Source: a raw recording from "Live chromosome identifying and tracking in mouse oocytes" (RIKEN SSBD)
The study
The authors film single live mouse oocytes in 3D by confocal microscopy for about 10 hours of meiosis I and follow individual chromosomes, asking how chromosome size and position on the spindle relate to segregation errors.

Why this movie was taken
It is one recording from that collection, of an oocyte from a young (7-9 week old) B6D2F1/J mouse; no drug treatment is recorded. Left panel: maximum projection of 17 planes 1.5 µm apart, with H2B-SNAP (chromosomes, magenta) and tdTomato-CENP-C (kinetochores, green); overlap looks whitish. Right panel: transmitted light, middle plane, same field. Each panel is 30.4 µm wide and covers only part of the oocyte. There are 202 frames, 3 min apart, from 0 to 604 min; time 0 is the start of recording. The first interval is 4.6 min, and frames 112-113 are black fillers within one 8.4 min interval. Probes for chromosomes 1 and 18 were imaged separately at these pauses and are not shown, so chromosomes cannot be identified by number. The field appears to follow the chromosomes, hiding their travel through the cell. The spindle is unlabelled and may lie at any angle; projection flattens depth. Contrast is fixed, without bleach correction.

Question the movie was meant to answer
How do the chromosomes and their kinetochores change in arrangement and position during meiosis I, and when?

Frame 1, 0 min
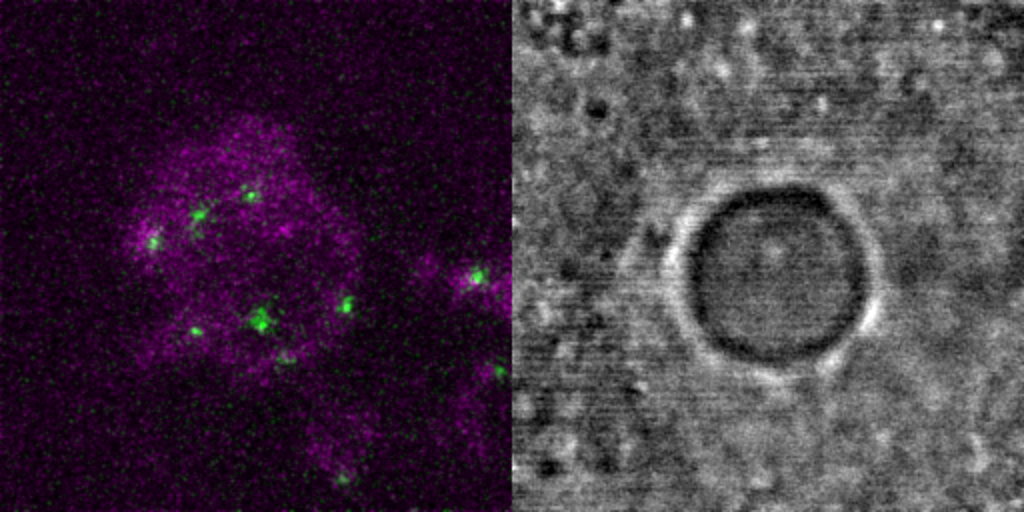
The mouse oocyte carries 20 bivalents, each a pair of homologous chromosomes linked by crossovers and sister cohesion. It holds them in prophase I, with high cAMP keeping CDK1 inactive, inside a large nucleus, the germinal vesicle. When CDK1 switches on, the nuclear envelope breaks down, the chromosomes condense, and a spindle assembles without centrioles. Kinetochores then capture microtubules over several hours. Separase finally cuts arm cohesin, so homologues part and one set goes into a polar body. H2B reports the chromatin, and CENP-C marks the inner kinetochores. Following both over 10 hours asks how each chromosome's position bears on its segregation.

The oocyte still appears to be at the germinal vesicle stage. The smooth sphere in transmitted light, about 11 µm across, is most likely the nucleolus, since a mouse germinal vesicle is usually more than twice that wide. H2B is dim but highest in a shell on the nucleolar surface, falling off within about 3 µm of it. This resembles the surrounded-nucleolus state of fully grown oocytes, in which chromatin is already partly condensed around the nucleolus (PMC10380668). A few H2B patches lie farther out, and no separate bivalents can be seen. CENP-C forms about ten foci, most beside the nucleolus. Forty sister-kinetochore pairs are expected, so centromeres are probably clustered in shared chromocentres, though some may lie outside the field. The nuclear envelope cannot be traced clearly, so its integrity is inferred from the persisting nucleolus.

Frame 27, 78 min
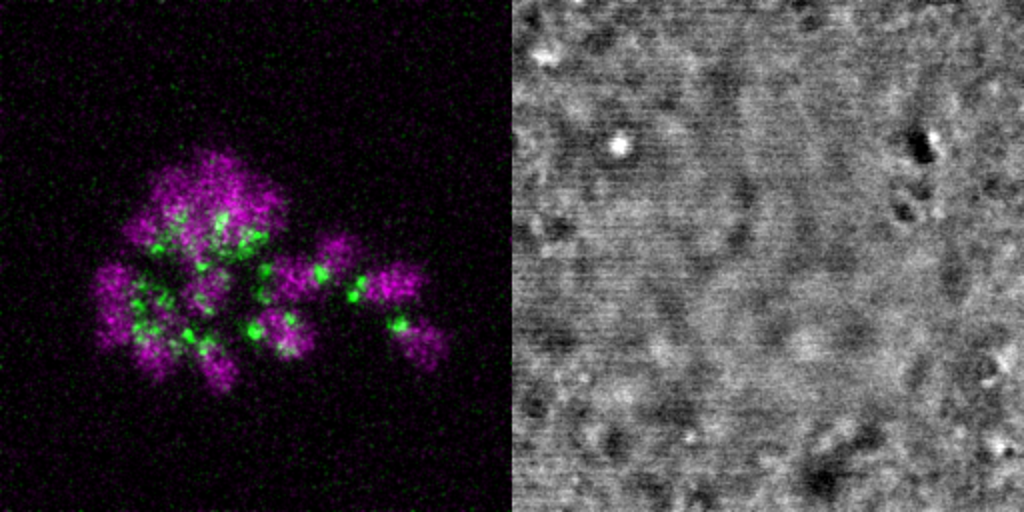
The oocyte has resumed meiosis and entered prometaphase I. The nucleolus is still sharply outlined at 15 min, turns faint and broken by 18-21 min, shrinks to about 6 µm at 24 min and is gone by 27 min, the expected result of CDK1 activation. The diffuse H2B signal away from the chromosomes fades steadily from the first frames, with no step, so the nuclear envelope probably broke down within this period but could have begun opening earlier. The chromatin collapses into the space the nucleolus occupied, then condenses into brighter, separate bodies, probably bivalents.

CENP-C resolves from about ten clusters into many foci, as the shared chromocentres come apart. By 51 min most kinetochores face inward, with chromosome arms pointing outward. Mouse chromosomes are telocentric, so this fits kinetochores drawn toward a central microtubule mass while chromokinesins push the arms out, though neither is labelled. From 66 min the group opens around a chromatin-poor centre, perhaps as that mass grows. Outlying chromosomes have moved closer to the main group, kinetochores leading, probably along microtubules. Paired kinetochores still lie on the same side of several bodies, so biorientation is not evident.

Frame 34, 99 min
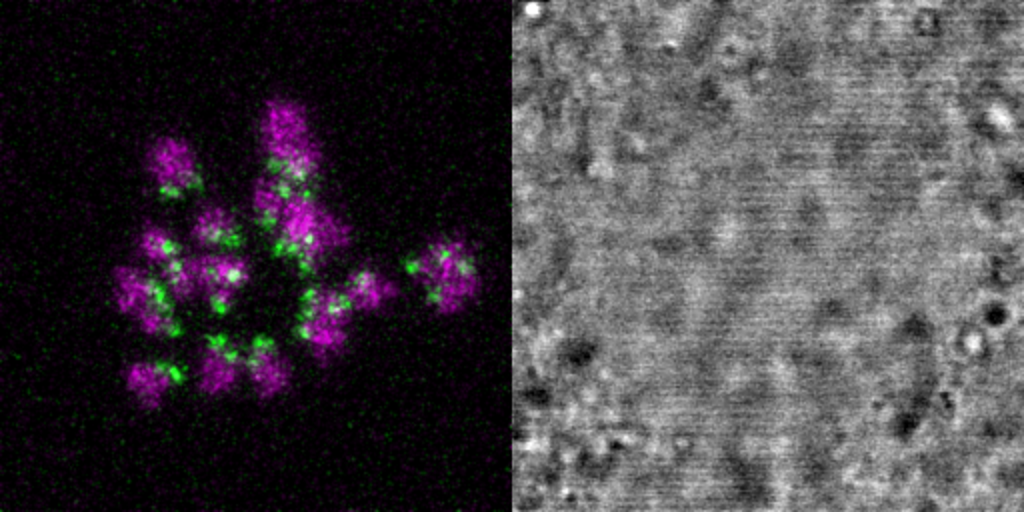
The bivalents are spreading outward over what is probably a growing microtubule ball, an early form of the prometaphase belt described in other mouse oocyte studies. The dense chromatin cap at one side comes apart into distinct bodies by 90 min, and the chromatin-poor centre widens to roughly 4-5 µm. CENP-C foci line much of its edge, with H2B-labelled arms outside, strengthening the earlier reading of kinetochores held inward and arms pushed out. Spreading may give each kinetochore better access to microtubules, although a turn of the group could also open the projected view.

The arrangement is still uneven: several bivalents on one flank string into a column by 93-99 min, while others overlap near the centre. Two outliers draw together by 99 min but have not joined the group, so their earlier approach has stalled. Many bodies still keep their CENP-C foci on one side, rather than at opposite ends, so stable biorientation remains unlikely.

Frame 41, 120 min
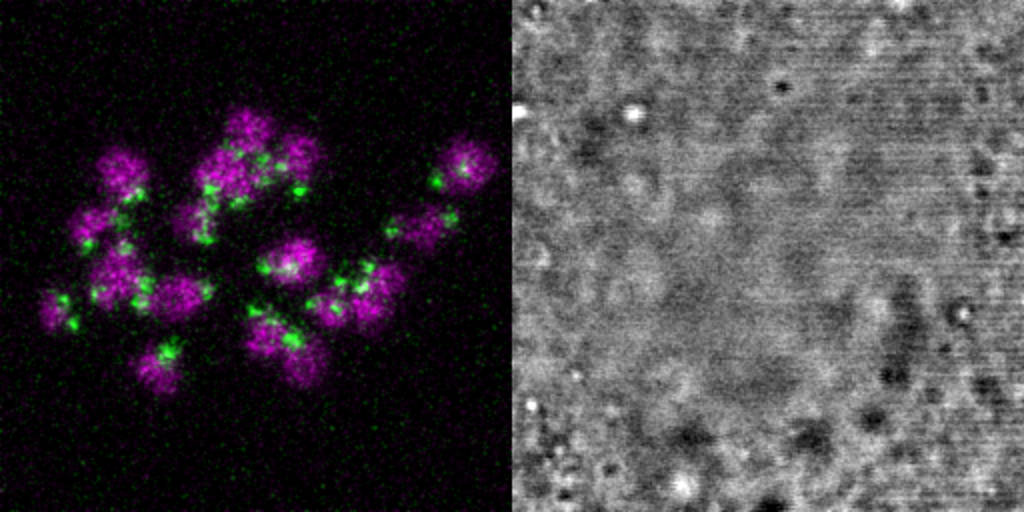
The bivalents keep spreading over what is probably an expanding microtubule mass, and a few now look stretched. The column on one flank breaks up by 105 min, leaving an open ring at 105-108 min with CENP-C still mostly facing its interior. The main group then widens from about 17 to 22 µm, mainly along one axis. That could be the ball starting to elongate, although a tilt of the group would also change the projected shape. One bivalent stays within the ring, perhaps above or below the centre.

The two outliers separate again by 114 min and line up as an arm of the group, without moving inward. The nearer one shows CENP-C at both ends of a thin, dim body by 120 min, as does a bivalent on the opposite flank from about 117 min. These are the first candidates for homologous kinetochores pulled apart, but such attachments are often transient or incorrect this early in mouse oocytes. Most other bivalents remain one-sided, so the oocyte is still in prometaphase I.

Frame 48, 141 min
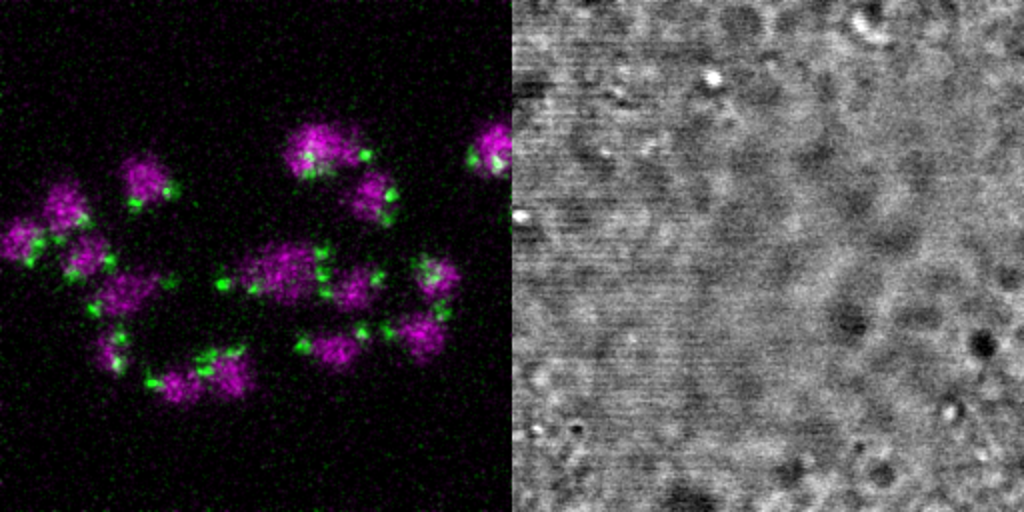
The microtubule ball is probably elongating into a bipolar spindle, carrying bivalents apart along its long axis. The main group spreads from about 22 to at least 27 µm, where the field cuts it off, while staying about 17 µm across. This strengthens the earlier elongation reading, although rotation of the group could still contribute. The two outliers leave the field by 138 min, so their fate is unknown. The bivalent that sat inside the ring appears to move out past its neighbours, perhaps sliding over the microtubule mass.

From about 135 min, several central and lower bivalents stretch roughly parallel to that axis, with CENP-C at opposite ends, up to 4-6 µm apart by 141 min; overlap may exaggerate the widest. Their shared direction suggests opposing pulls on homologous kinetochores. Bivalents on the opposite flank and at one end still have CENP-C facing inward, so biorientation is partial and the oocyte remains in prometaphase I, with no metaphase plate.

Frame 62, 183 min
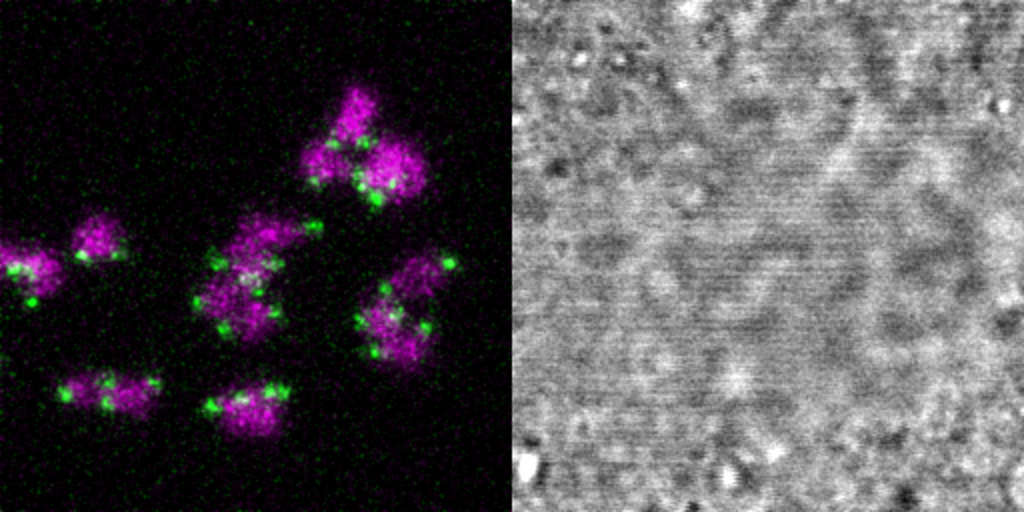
The oocyte is bringing more bivalents under two-sided pull, yet it is not gathering them into one plate. By 147-153 min the array opens into two groups about 6-9 µm apart. Some seven bivalents form an arc at one end, several with CENP-C facing the gap. In the other group, several lie side by side, stretched in parallel with CENP-C at opposite ends, as expected when homologous kinetochores are drawn toward opposite poles of a bipolar spindle. Their shared orientation supports the elongation reading better than a simple turn of the group. The longest bodies, at 6-7 µm, are probably two bivalents overlapping or end to end.

The order does not hold. By 177 min the stack breaks up and some members look rounder, so attachments may be releasing and re-forming, although tilting would also shorten them. By 183 min two loose groups sit about 10 µm apart.

One bivalent splits away from the stacked group at 153-156 min and moves outward, its CENP-C facing back toward the group, consistent with a pull by one pole. Two others enter the field: a slender one by about 159 min, which lines up stretched with the group by 165 min, and a bright one from about 165 min. They may be two of the three that left earlier. By 183 min the one that split off, the bright one and a third cluster together, CENP-C facing the cluster's interior or the main group, so they probably lack biorientation. Several bivalents of the arc leave the field. The oocyte remains in prometaphase I.

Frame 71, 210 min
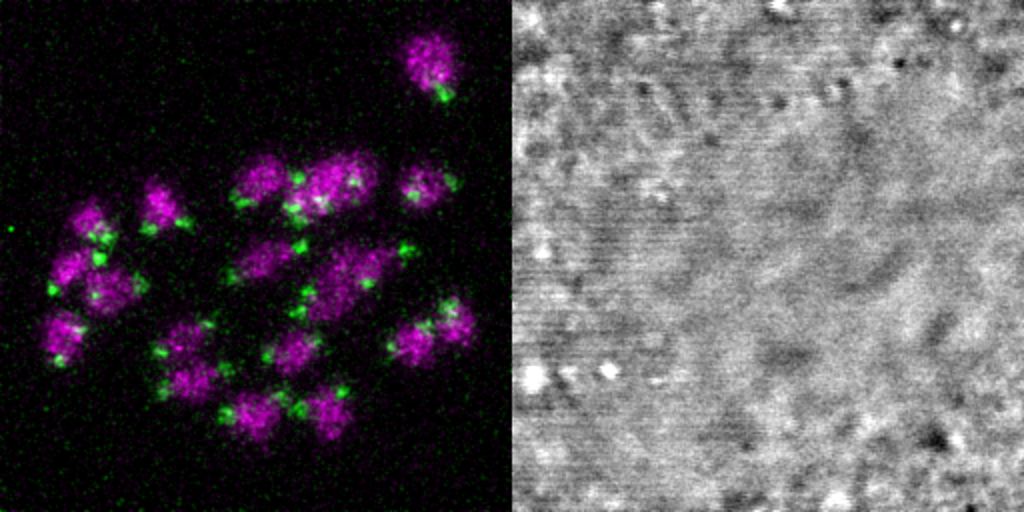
The oocyte has regained two-sided pull on many bivalents, although they remain scattered along the spindle instead of forming a plate. Between 186 and 201 min the crowded central group opens into separate, slender bivalents. By 201-204 min at least five lie parallel, with CENP-C at opposite ends, typically about 4-5 µm apart. The stretch lost by 177 min has therefore returned along a shared axis, as expected if attachments release and re-form, though tilt could still contribute.

The cluster of three also comes apart. One member shows CENP-C on opposite sides from about 198 min, so it may be biorienting. The outermost moves from about 4 to 9 µm away from its brightest neighbour, with its CENP-C gathered at the end facing the group. Both homologues are probably tethered to the same pole.

Bivalents return at the opposite end as the field shifts, bringing about 18-20 into view. Several keep CENP-C inward, so prometaphase I continues.

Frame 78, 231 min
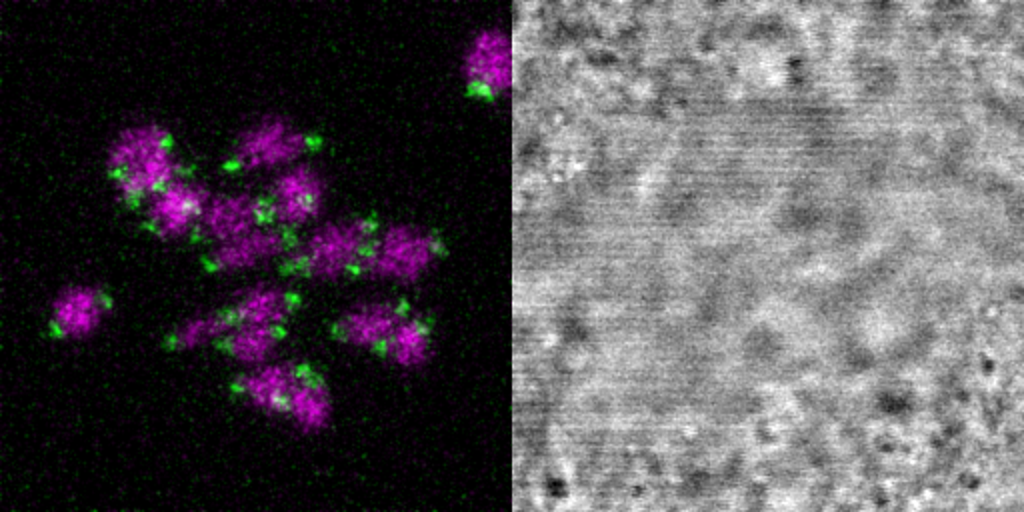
The oocyte now seems to be gathering its bivalents toward the spindle's middle, a first sign of congression. Between 216 and 222 min, the bivalents strung along one end move inward in a clump, and by 231 min the main group spans about 20 µm along the probable spindle axis, down from about 26. One bivalent stays behind at that end. It and the outlier at the opposite end remain about 27-29 µm apart, so turning or shortening of the whole array is a less likely cause.

Many bivalents keep CENP-C at opposite ends along the shared axis. The straggler also shows foci on opposite sides by 231 min, perhaps newly bioriented but not yet drawn in. The outlier keeps its CENP-C together on the group-facing end, sometimes as two side-by-side foci, consistent with both homologues attaching to the same nearby pole. The gap to its neighbours widens as they gather.

The gathered bivalents overlap in an irregular mass, not a plate, so prometaphase I continues.

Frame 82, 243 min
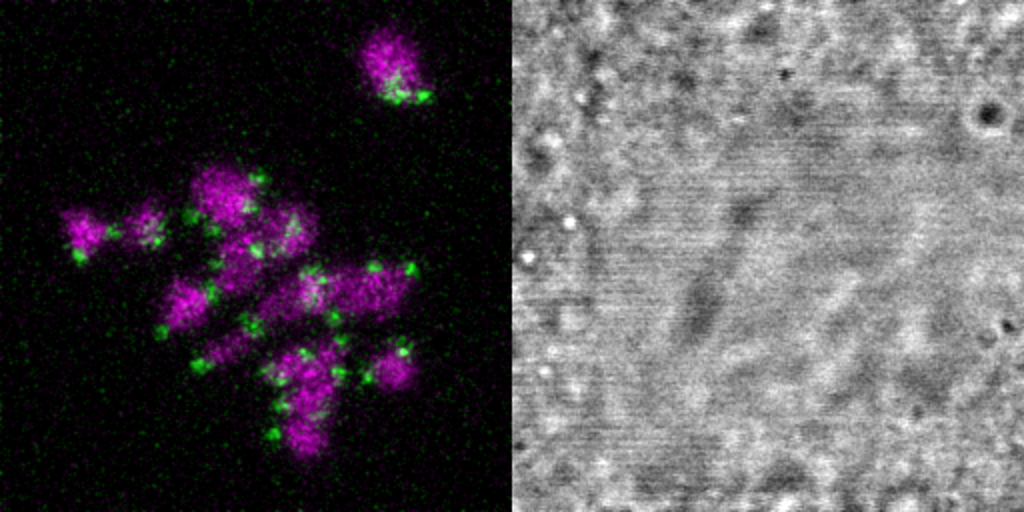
The oocyte is drawing its straggler into the main group, although congression is not one-way. The straggler keeps CENP-C at opposite ends, parallel to its stretched neighbours, and closes most of its gap with them by 240-243 min, supporting the earlier guess that it had just bioriented. The bivalents now form a loose, slanted band across their shared stretch axis, probably the start of a metaphase-like arrangement but not yet a plate.

Other bivalents move away. A small one appears beyond the group at 237 min, lies beside the outlier at 240 min, and has probably merged with it in projection by 243 min. Both carry CENP-C on the group-facing side, consistent with poleward transport to a shared nearby pole. Its origin is uncertain. On the opposite flank, two bivalents string outward from the band.

The outlier and straggler are now about 19 µm apart, down from 28. The straggler's inward travel explains only part of this, so spindle tilt or outlier movement probably contributes. Prometaphase I continues.

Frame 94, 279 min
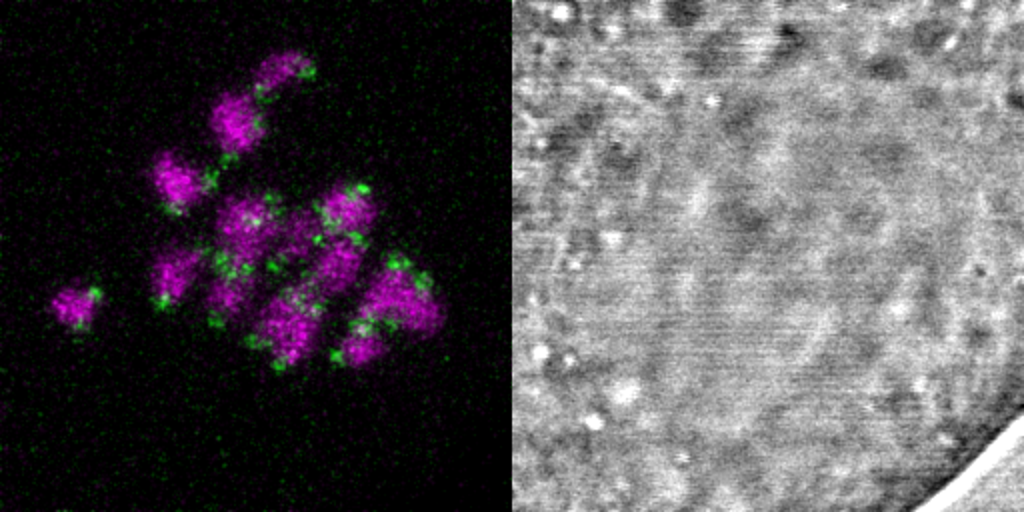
The oocyte is now drawing in its outlying pair, while the metaphase-like band briefly tightens and then loosens. Two bodies separate within the outlier by 261 min, supporting the earlier guess of overlap. Their brighter member closes from about 12 µm to about 5 µm from the nearest bivalent of the group by 279 min. The slender member shows CENP-C at both ends from 273 min, consistent with new biorientation; its partner's attachment is unclear.

By 267 min most bivalents form a slanted band about 17 µm long with CENP-C along both edges, the most plate-like arrangement so far. It breaks into clusters by 273 min, so alignment is not yet stable. On the opposite flank, one of the two strayed bivalents rejoins by 261 min. The other stays 6-8 µm out without CENP-C at opposite ends, probably not bioriented.

The oocyte surface enters the field from 255 min, and the group moves from about 18 to 15 µm from it. This may begin actin-driven spindle migration, though tilt or drift could contribute.

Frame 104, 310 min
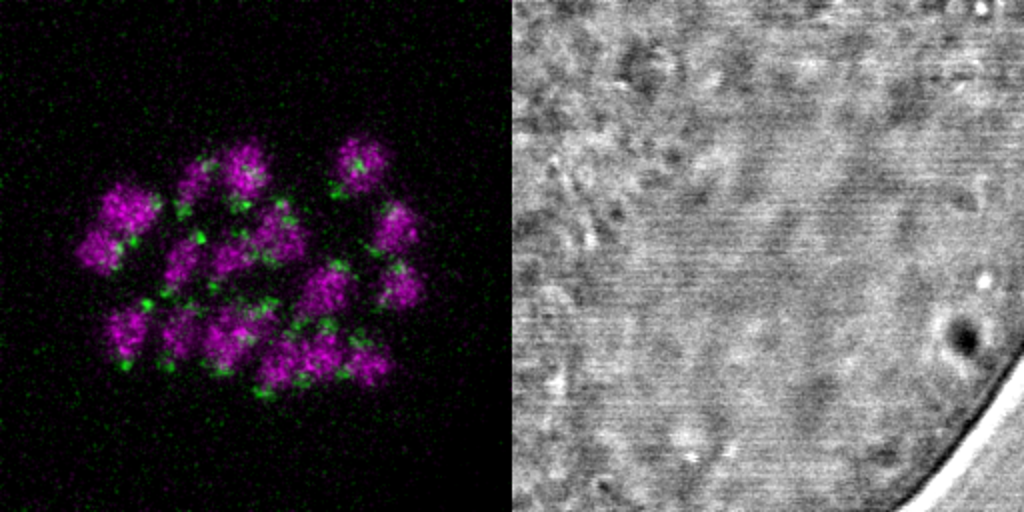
The oocyte has brought its last outlying bivalents into one array, although it has not built a tight plate. The stray bivalent on the opposite flank closes from about 6 to 3-4 µm from its nearest neighbour by 294 min and then stays with the group. The former outlying pair also comes in. Its slender member slips past its brighter partner, then keeps CENP-C at opposite ends, about 3 µm apart, from 300 to 310 min, supporting the earlier biorientation reading. The brighter partner's foci still mostly face the group, so its attachment remains unsettled.

The crowded central clusters meanwhile open into spaced bivalents, many stretched in parallel, across about 20 by 15 µm. These loose rows could be a plate seen obliquely or bivalents still scattered along the spindle. Several rim bivalents keep CENP-C inward. That fits late prometaphase I, but bioriented telocentric bivalents with their arms outward at the rim of a tilted plate could look the same. The group lies only slightly closer to the oocyte surface, leaving spindle migration unproven.

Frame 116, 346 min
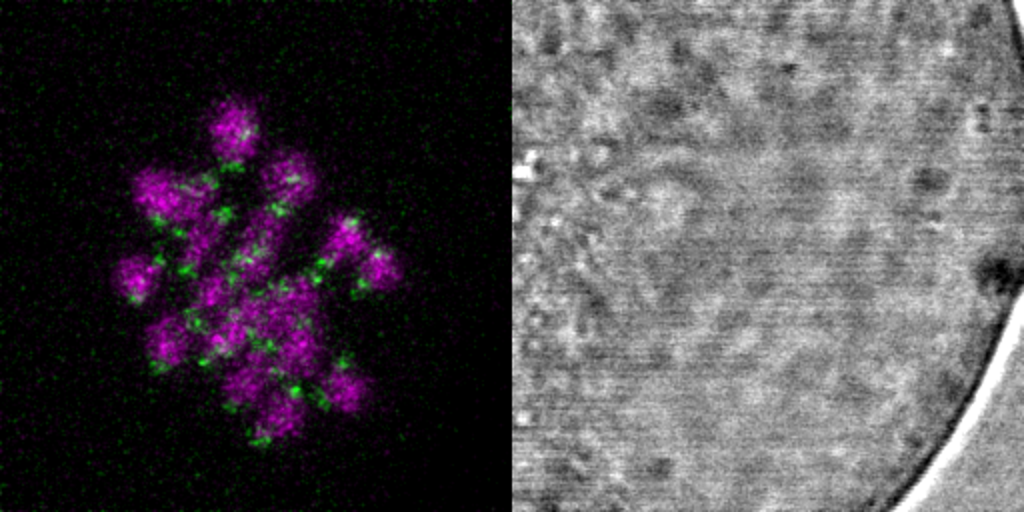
The oocyte is reshaping its bivalent array without gathering it into a plate, so late prometaphase I continues. The array narrows from about 20 to 17 µm and lengthens from about 15 to 20 µm across that direction, changing mostly after 322 min. Bivalents on both flanks move inward while those at the two ends move apart, so a simple turn within the image plane cannot explain it. A longer, narrower spindle is possible, but so is a turn in depth.

Several inner bivalents stay stretched side by side, with CENP-C at opposite ends, consistent with sustained two-sided pull. The array now lengthens at an angle to their shared axis, making bivalents scattered along the spindle somewhat likelier than the oblique plate proposed earlier. At the upper end, two rim bivalents have CENP-C on their group-facing sides and over their bodies, so their orientation is unclear.

The group lies about 14 µm from the oocyte surface, barely closer than before, so spindle migration remains unproven.

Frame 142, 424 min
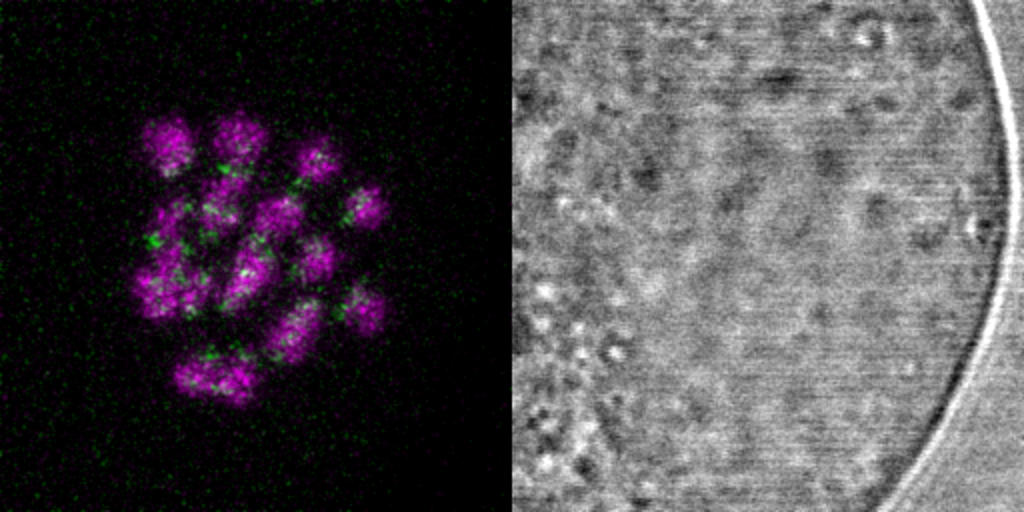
The oocyte is packing its bivalents into a more compact, evenly spaced array, so a metaphase I plate seen obliquely is becoming plausible. At 373-385 min, one flank bivalent and a row of three stand apart from the rest, but both rejoin by 397 min. The row of three keeps CENP-C at opposite ends while outlying, so two-sided pull probably precedes their return. By 424 min the array measures about 15 by 17 µm, down from 17 by 20.

The shared stretch axis swings by 373 min, then returns by 412 min, when bivalents lie in parallel rows. This suggests the spindle is turning. By 424 min several bivalents look rounder, with CENP-C over their bodies, as expected if the spindle axis tilts toward the viewer. That weakens the earlier preference for bivalents scattered along the spindle, though projection cannot settle it.

No set of homologues has separated, so anaphase I has not begun. The group remains about 14 µm from the oocyte surface, giving no sign of migration.

